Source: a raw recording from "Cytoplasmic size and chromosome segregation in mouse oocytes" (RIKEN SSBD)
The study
The authors artificially halve or double the cytoplasm of mouse oocytes, film them through meiosis I alongside controls, and ask whether cytoplasmic volume matters for the spindle and the chromosomes.

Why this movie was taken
It is one recording from a collection made to compare oocytes of different sizes. Whether this oocyte is halved, doubled or control was not recorded; the file name only suggests a link to Figure 1C. Left panel: confocal fluorescence, a maximum projection of 11 planes 4 µm apart. The archive names no markers: green (EGFP) is probably spindle microtubules and magenta (mCherry) probably chromosomes, both inferred. Right panel: transmitted light, middle plane only. Field 53 µm, 0.119 µm per pixel, so the whole cell may not be in view. 161 frames, about 5.17 min apart, 0 to 826.8 min; the stage at the first frame is not recorded. 39 frames are missing and black. Jumps of the whole field are probably re-centring. Images are smoothed, with one fixed contrast per channel (gamma 0.8), so a weak channel can be mostly background; bleaching is uncorrected.

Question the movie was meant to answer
How do the spindle and chromosomes behave over time in an oocyte, and does this depend on cytoplasmic size?

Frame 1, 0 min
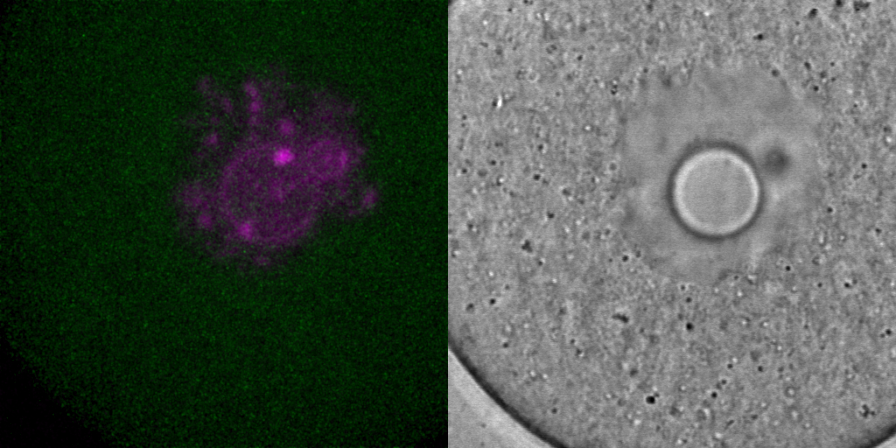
This mouse oocyte is still in prophase I arrest, before meiotic resumption, with its large nucleus, the germinal vesicle, intact. The nucleus shows in transmitted light as a smooth, organelle-free zone about 23 µm across within granular cytoplasm, holding a round nucleolus of roughly 10 µm. The probable chromosome marker outlines that nucleolus as a ring and extends in patches through the nucleoplasm, so the chromatin is not yet condensed into separate bivalents. The brightest spots are probably clustered pericentromeric heterochromatin, and a smaller dark body beside the nucleolus may be a second nucleolus.

The probable microtubule marker is faint and diffuse across the cell and drops outside it; no spindle or focused asters are evident, although the weak signal may be largely background.

In mouse oocytes generally, Cdk1 activation breaks down the nuclear envelope and releases the chromosomes into the cytoplasm. Microtubules from many acentriolar organizing centres then build a bipolar spindle, which aligns the bivalents and moves to the cortex for a highly asymmetric division. The study asks whether cytoplasmic volume, which could set component supply and dilute nuclear factors, affects the spindle and chromosome segregation. The cell extends beyond the field and its manipulation is unrecorded, so this frame cannot assign its size class.

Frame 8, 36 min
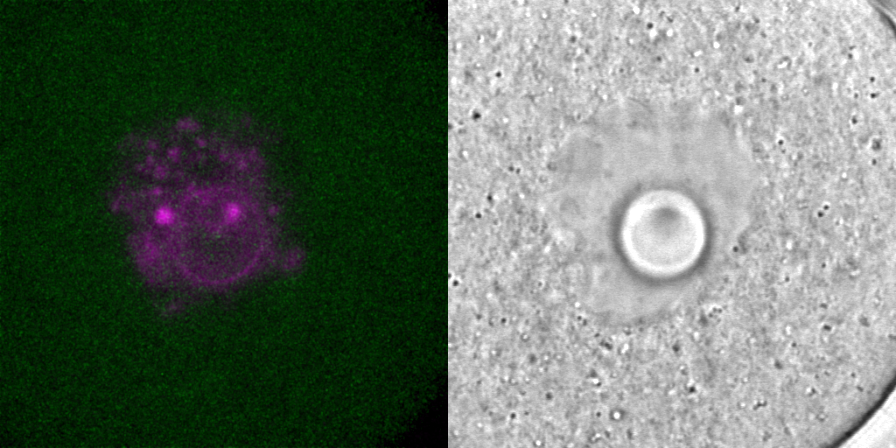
The oocyte has not broken down its nuclear envelope after 36 minutes: the germinal vesicle still excludes cytoplasmic granules, and its nucleolus remains about 10 µm across. In mouse oocytes the nucleolus usually disassembles around envelope breakdown, so this argues that Cdk1 activity is still below the level needed for it.

The nuclear contents are nonetheless mobile. The smaller dark body meets the large nucleolus by 5 min, and by 26 min its shadow lies over it. This could be nuclear rotation, drift within the nucleoplasm or early fusion; so small a body would barely enlarge the nucleolus. The nuclear outline also changes between frames and is scalloped now, probably because cytoskeletal forces push on a flexible envelope.

The probable chromatin still traces the nucleolar rim, with two bright foci and small spots in the nucleoplasm. Those spots could signal early condensation, but similar ones come and go, so I would not call it yet. The probable microtubule marker shows no asters or spindle.

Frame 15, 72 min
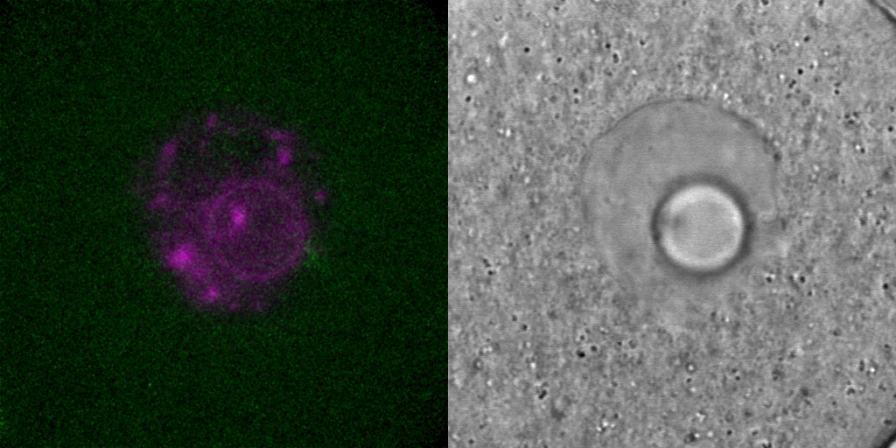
The oocyte is still arrested at the germinal vesicle stage, but the first sign of local microtubule organization has appeared. A faint patch of the probable microtubule marker shows just outside the nucleus, on the side where the nucleolus lies, at 62 min and persists at 67 and 72 min, so it is unlikely to be noise. It is probably a perinuclear microtubule-organizing centre; in mouse oocytes these gather at the nucleus before breakdown. No spindle has formed.

The nuclear contents have turned together. The dark body shifts about a quarter turn around the nucleolus, and the two bright chromatin foci move the same way, favouring rotation over independent drift. The dark body remains distinct, so fusion is not complete.

The envelope has changed from scalloped to smooth and round, probably because the forces deforming it have eased. Its edge beyond the nucleolus is blurred, which could be focus, and the intact nucleolus argues against breakdown. Some chromatin patches now line the nuclear periphery, but no separate bivalents are resolved.

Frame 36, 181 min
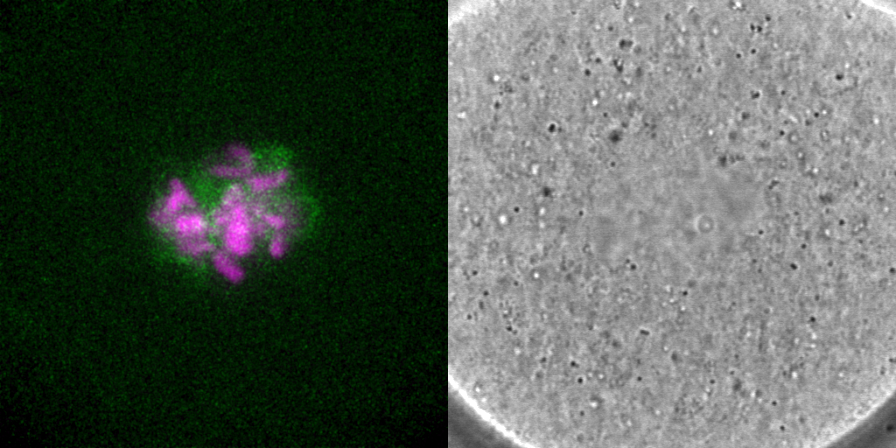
The oocyte has resumed meiosis and begun assembling a spindle. Nuclear envelope breakdown falls between 150 and 165 min: at 150 min the germinal vesicle and nucleolus are intact, at 160 min the nuclear outline is buckled and the nucleolus has shrunk, and by 165 min the nucleolus is gone and only a smaller, poorly bounded clear zone remains. Cdk1 activation is the probable trigger. By 181 min granules have largely filled that zone; a tiny ring within it may be a nucleolar remnant.

Chromatin condenses from faint patches into bright strands, densest near the former nucleolus, then into separate chunky bodies, probably bivalents, gathered into a tighter group. Before breakdown at least two microtubule patches are present together, at 83 to 109 min: one at the nuclear edge beside the nucleolus, and one that starts several micrometres outside the nucleus and reaches it by 119 min, as a cytoplasmic organizing centre drawn to the nucleus would. By 181 min microtubules lie among and around the chromosomes without clear poles, probably an early microtubule ball, consistent with chromosome-driven growth.

The dark body separates from the nucleolus by 124 min, so my suggestion of early fusion was wrong. The cell edge's curvature suggests a diameter near 68 µm, arguing against doubling but not separating halved from control.

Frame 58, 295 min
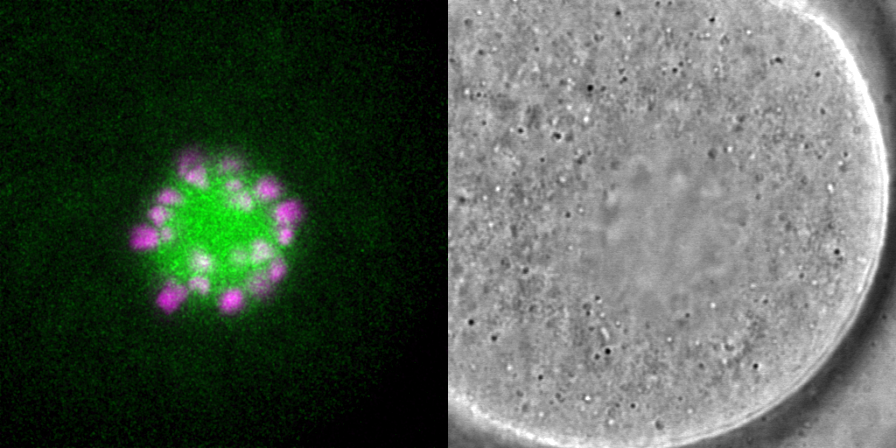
The oocyte has moved from early spindle assembly into prometaphase, with its chromosomes carried outward around a growing microtubule mass, and the whole spindle has begun to leave the cell centre. Microtubule signal rises most between 181 and 202 min, fitting amplified nucleation and organizing-centre recruitment. Chromosomes once mixed with microtubules thin out from the middle by 202 to 217 min and by 274 to 295 min form a ring about 20 µm across. Clumps have resolved into compact bodies, probably mostly single bivalents.

In other mouse oocyte work, bivalents congress over the surface of a still-spherical spindle to such a prometaphase belt at the rim of its future equator (PMC12457643). The nearly empty centre favours a belt seen close to end-on over chromosomes covering a sphere; those lying inward on one side suggest tilt. A microtubule taper at 202 min shortens and disappears by 238 min, perhaps an unstable pole or a turning spindle.

The spindle lies within about 3 µm of the cell's middle until 212 min but about 8 µm from it by 295 min, and the nearest cortex comes from 33 to 24 µm away. The cell's outline in this plane stays 64 to 69 µm across, so re-centring or refocusing does not explain the shift. This is the start of migration, though what drives it is not reported here.

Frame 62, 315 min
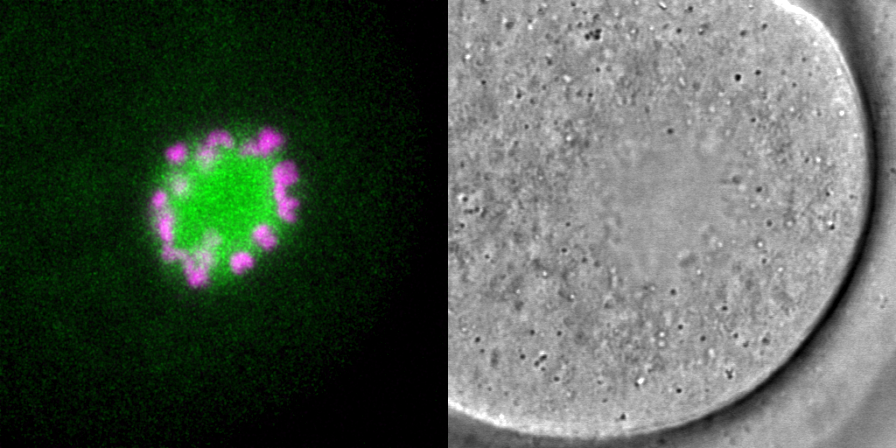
The oocyte stays in prometaphase, holding its bivalents in a belt around the microtubule mass while that belt becomes cleaner and the spindle drifts farther from the cell centre. The bodies keep much the same order around the ring, so they appear to be adjusting within the belt rather than being reshuffled. Fewer chromosomes overlap the microtubules by 310 to 315 min, and the central gap is clearer. Arm-directed outward forces and microtubule sorting would probably produce this, although slow turning of the belt could hide some overlap too.

Between 310 and 315 min the ring narrows to an oval, about 20 by 16 µm, and chromosomes on its two longer sides bunch into short rows. A tilting spindle would foreshorten the ring this way; the microtubule mass beginning to elongate could also do so, and one frame cannot decide. No poles are yet clear.

The spindle now sits about 10 µm from the cell's middle, against 8 µm at 295 min, and about 22 µm from the nearest cortex. The edge contrast changes with focus, but the fitted cell width stays near 66 µm, so slow migration continues before the spindle is visibly bipolar.

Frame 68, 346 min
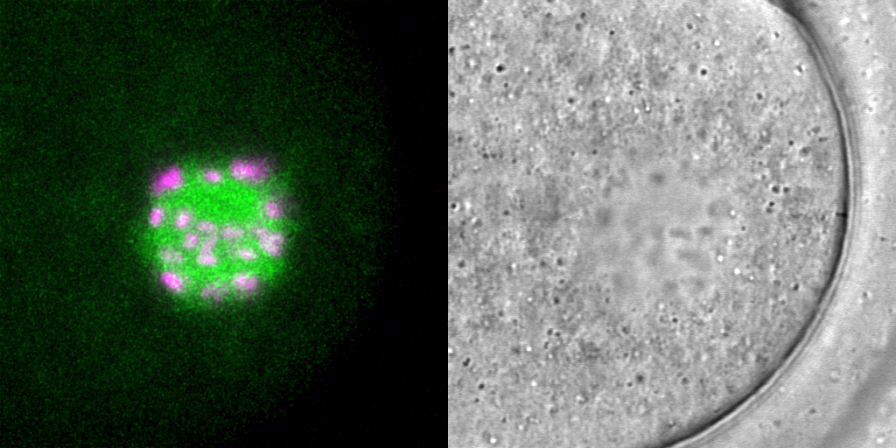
The oocyte is still in prometaphase, but the bivalent belt has lost its clean outline as chromosomes now lie across the microtubule mass. By 331 min, bodies from both long sides overlap the microtubules. By 341 to 346 min they meet in one half, leaving a microtubule-rich gap between this cluster and a short row at the opposite margin.

Bivalents remain on all sides, and the group stays about 16 µm across in both directions, so turning of a thin, rigid belt cannot explain this alone. More likely the belt is broad or warped and is turning, or bivalents are moving over the mass as attachments change; the projection cannot separate these. The previous note's cleaner belt was therefore transient, or partly a matter of viewing angle.

Chromosomes in the cluster also appear in the middle plane of transmitted light, as oval bodies in the granule-poor zone. No clear poles or metaphase plate have appeared. The still poleless spindle nonetheless keeps migrating: it is now about 13 µm from the cell's middle, against 10 µm at 315 min, and the nearest cortex is 19 to 20 µm away.

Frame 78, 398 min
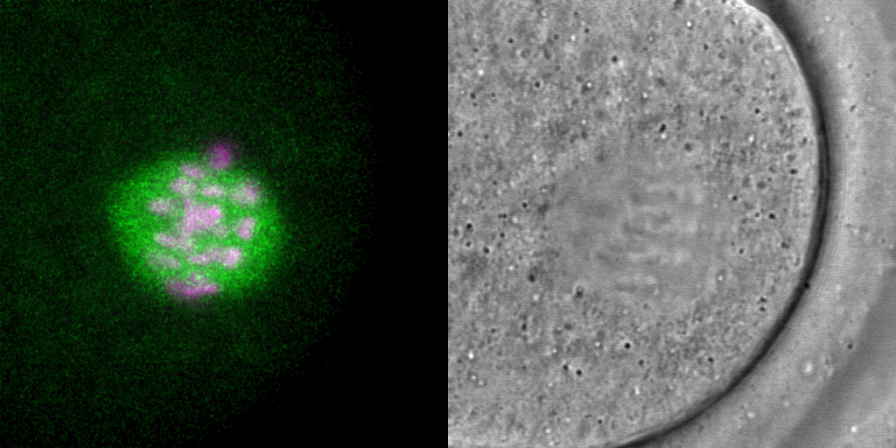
The oocyte's spindle is now showing a bipolar layout, still in prometaphase. From 362 min, chromosome-poor microtubule regions flank a broad bivalent band on two opposite sides, and they persist to 398 min. The spindle spans about 21 µm along this axis; the band is roughly 13 µm wide and 19 µm across the spindle. The most likely cause is a broad belt turning from near end-on toward side view, probably with some pole-to-pole elongation by microtubule sorting. This favours the broad-belt reading of the previous note.

Many bivalents now lie lengthwise along the axis, as they would if microtubules pulled their homologous kinetochores toward opposite poles, though tension is not measured here. Their wide scatter shows that no tight metaphase plate has formed, and the poles remain broad, as is common in acentriolar spindles.

One chromatin body protrudes beyond the microtubules from 362 min. It sits at the belt's rim rather than a pole, so it is probably a peripheral bivalent. Migration pauses while the spindle becomes bipolar: from 346 to 398 min it holds about 19 µm from the nearest cortex and 13 to 15 µm from the cell's middle.

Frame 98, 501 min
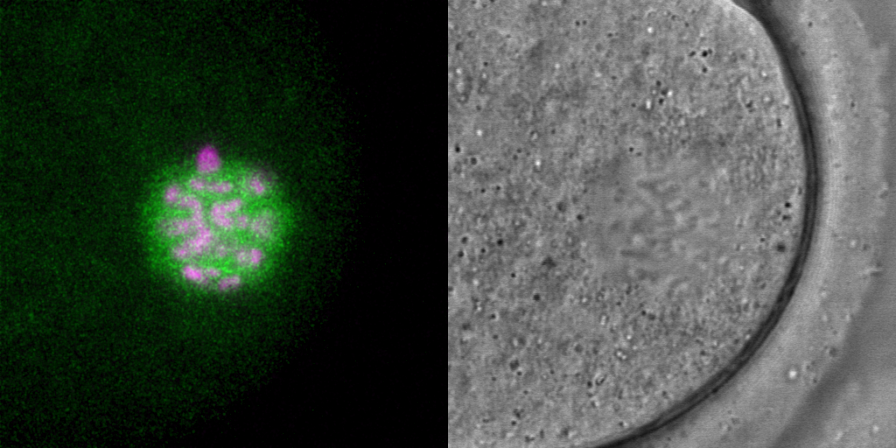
The oocyte is still in prometaphase to early metaphase: its bivalents gather toward the equator, but no tight plate has held. The spindle axis swings obliquely from 413 to 465 min and returns near its former direction by 486 min. A chromosome lies off the band toward one pole at 450 and again at 465 to 470 min, and appears to be drawn in by 486 min. At 486 min the band is about 10 µm wide, against 13 µm at 398 min, within a spindle of similar length, which suggests real congression.

By 501 min the spindle looks rounder, about 18 by 16 µm, and the bivalents spread out again. Turning partly end-on would probably explain both; true shortening with lost alignment is possible. No two separated sets are visible, so I would not call anaphase. A chromatin body persists at the equatorial rim, so it is peripheral rather than stranded at a pole.

Migration resumes after its pause. The spindle centre goes from 19 to about 16.5 µm from the nearest cortex by 450 min and to 15.5 µm by 501 min, now about 17 µm from the cell's middle. In other mouse oocyte work such migration is actin-driven; cell rotation alone would not carry a spindle away from the cell centre.

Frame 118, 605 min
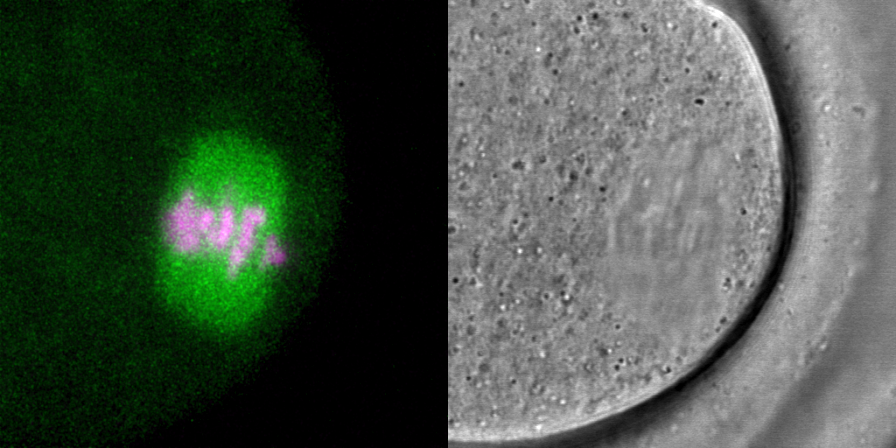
The oocyte has reached a bipolar metaphase-like state, with its bivalents drawn into a compact but uneven plate and no anaphase. At 517 min, bivalents are scattered as separate dots across a round spindle, including its centre. By 553 min they form a band with microtubule-rich regions on both sides, so the rounder spindle at 501 min was indeed turning end-on rather than losing alignment. The dots also show that bivalents have moved in from the prometaphase belt, whose centre was empty at 295 min, probably as biorientation replaced outward arm forces.

From 553 to 605 min the band narrows only slightly, from about 9 to 8 µm, while the spindle stays 23-24 µm long. A body standing off the band toward one pole at 568 min is largely back by 605 min; another remains at the equatorial rim.

Migration brings the spindle centre from 15.5 to about 12 µm from the nearest cortex by 522 min, before the axis swings into view, and it then holds there, about 19-20 µm from the cell's middle. The long axis comes to lie nearly parallel to the cortex, so the spindle has become cortical without leading pole-first.

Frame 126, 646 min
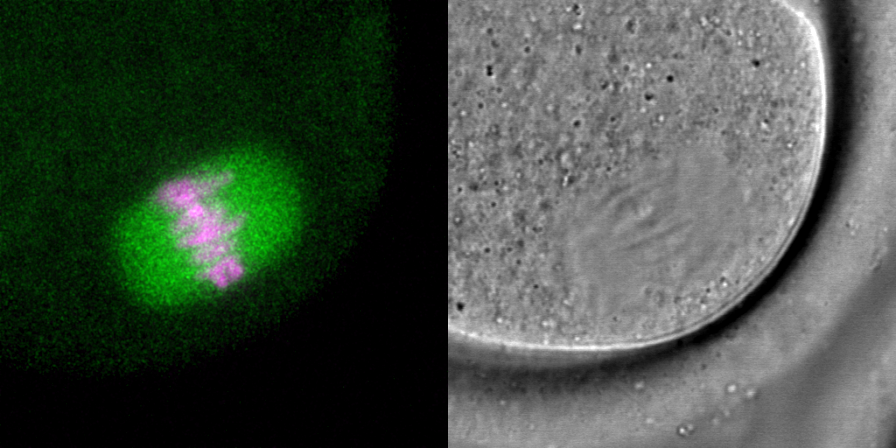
The oocyte holds its bipolar metaphase-like spindle without entering anaphase, while the bivalents settle into a more continuous plate. Most chromatin at 646 min lies in a ragged band about 6-7 µm wide, slightly narrower than at 605 min, within a spindle still about 22-24 µm long. The rim body that stuck out beyond the microtubules is pulled in by 620 min, probably through biorientation. Some chromatin still reaches toward one pole, at 620 and again at 646 min, so alignment is good but imperfect. Striations along the spindle axis in transmitted light are probably stretched bivalents or microtubule bundles.

Between 620 and 646 min the spindle and plate turn together by several tens of degrees, as the cell outline shifts in the same sense. Whole-cell rotation plus re-centring would explain most of this. The spindle centre stays about 12-13 µm from the nearest cortex, with its axis now nearly parallel to it, so no further approach is evident. The migration that would set up an asymmetric division remains incomplete.

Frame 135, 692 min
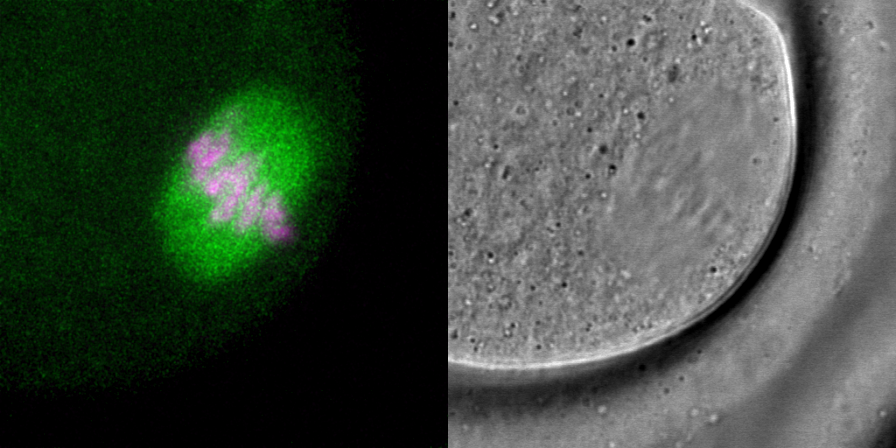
The oocyte remains at a bipolar metaphase I-like stage, 8.8 to 9.0 hours after envelope breakdown, with no separating chromosome sets. It therefore gives no sign that APC/C has triggered cohesin cleavage. Bivalents shift within the plate: they spread into distinct bodies with gaps at 682 min, then form a row of parallel bars about 6-7 µm long by 692 min. Their alignment with the spindle axis fits homologous kinetochores pulling toward opposite poles.

A thin chromatin arm reaching toward one pole persists to 682 min and is faint by 692 min, probably a bivalent being drawn in or turned out of view. The rim body protrudes again at 651-661 and 692 min, so its earlier pull inward was not lasting.

The spindle stays about 24 µm long but rocks, turning roughly 30° between 682 and 692 min and lying farther along the cortex. Cell rotation or spindle movement could cause this. Its centre remains about 12 µm from the nearest cortex, so migration has not advanced measurably.

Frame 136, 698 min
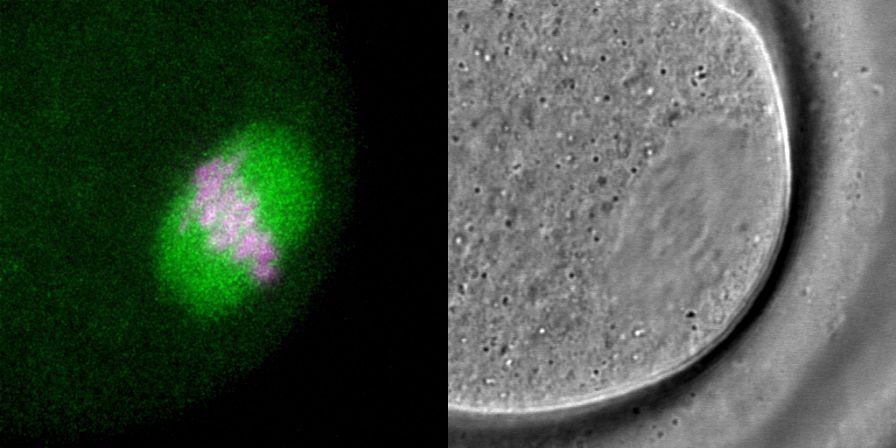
The oocyte stays in a metaphase I-like state, and no chromosome sets have separated. The bivalents remain joined in one band about 16 µm long within a spindle still near 24 µm, so anaphase has not begun.

Within the band, the parallel bars seen at 692 min overlap into a more continuous, knobbly mass. The band has turned roughly 10-15° and the spindle axis somewhat less, in the same sense. Most of this is probably a small roll of the spindle, which would stack bivalents in projection; they may also be shifting along their fibres. At the end of the band farther from the cortex, thin chromatin arms now reach toward both poles, a short one toward one pole and a longer one toward the other. They may be the two ends of one bivalent stretched between opposite poles, or two neighbouring bivalents.

The cell outline shifts with the spindle, so most of the displacement is re-centring. The spindle's organelle-poor zone is now clearly outlined, and one half of it may lie about 1 µm nearer the cortex. That is too little to call migration.

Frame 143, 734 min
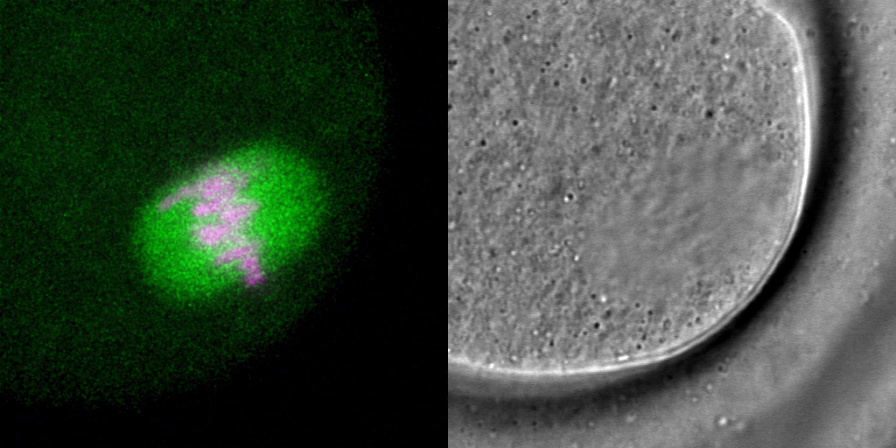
The oocyte is still at metaphase I, about 9.5 to 9.7 hours after envelope breakdown, but its spindle has turned inside the cell. The long axis swings about 40° by 718 min and comes back about 10° by 734 min, so one pole, then 3.5 to 5 µm away, points obliquely toward the cortex it had lain alongside. The spindle also looks slightly shorter at 713 to 723 min, so it probably tilts out of plane as well. The cell outline mainly shifts without turning to match, which favours spindle movement, although the cytoplasm could rotate within an unchanged outline. A tilted spindle might precede a pole-first approach, but the spindle centre remains about 12-13 µm from the cortex.

The bivalents loosen into distinct bodies at 713 min, show as bars along the spindle axis at 723 min, and form a jagged plate by 734 min. At the end of the plate farther from the cortex, chromatin arms reach toward both poles at 713 to 723 min; at 734 min the one toward the pole farther from the cortex is distinct, about 5 µm long, and the other faint. One long bivalent stretched by bioriented homologues could give such a pair, as could two neighbours. With no second chromosome set separating, this is not anaphase. The rim body also persists.

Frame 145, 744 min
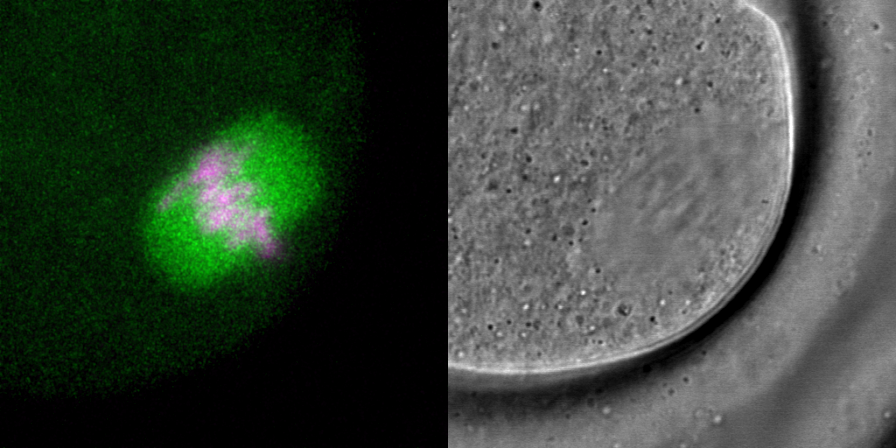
The oocyte remains at metaphase I, and its spindle swings back instead of heading pole-first into the cortex. The long axis turns about 13°, all of it by 739 min, so that it lies closer to parallel with the nearest cortex again. The near pole stays about 5 µm from the cortex while the far pole comes from about 12.5 to 11 µm, after a closer pass at 739 min. The spindle centre stays about 12 µm from the edge, so the tilt was a passing rock and has not led to further approach. The cell outline hardly rotates, so the spindle or the cytoplasm around it is turning, probably under fluctuating actin- or flow-driven forces that do not add up to net movement.

The bivalents form a more overlapping but still ragged plate across a spindle still about 24 µm long. Thin chromatin arms still reach toward both poles, clearest at 739 min and fainter at 744 min, from the end of the plate farther from the cortex. The rim body still protrudes on the cortical side. Alignment is therefore incomplete, and no chromosome sets have separated.

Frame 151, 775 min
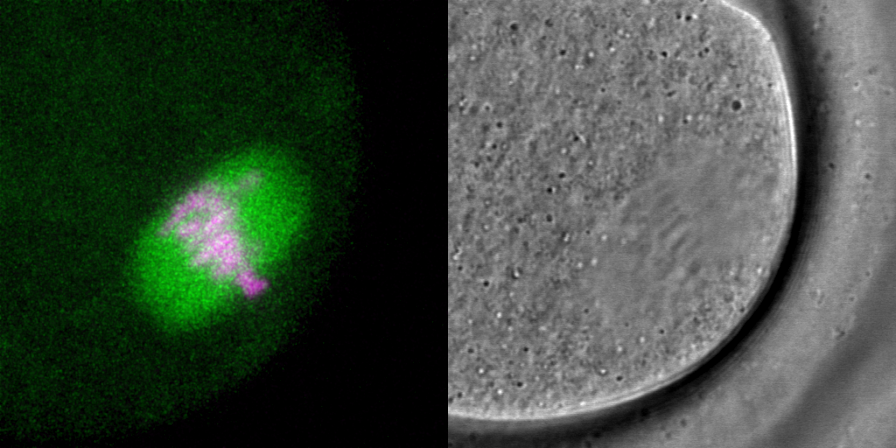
The oocyte is still held at metaphase I, now about 10.2 to 10.4 hours after envelope breakdown. Its bivalents keep adjusting without splitting into two sets. In other mouse oocytes, anaphase and polar body extrusion came 7 to 9 hours after breakdown (PMC6168559), so this is late, though not clearly an arrest. Imperfect attachments could be keeping APC/C restrained, but checkpoint activity is not measured here.

The plate loosens and tightens within a spindle still about 24 µm long. Bivalents show as short bars along the spindle axis at 770 min, and matching striations are visible in transmitted light. The arm toward the pole farther from the cortex is still visible at 754 min but no longer distinct by 775 min, while chromatin reaches toward the opposite pole at 754, 770 and 775 min. The rim body shortens toward the microtubule margin at 770 min, then protrudes as a compact knob by 775 min, so its capture remains unstable.

The spindle turns only slightly and stays 11-13 µm from the nearest cortex; its displacement matches that of the cell outline, so migration remains stalled.

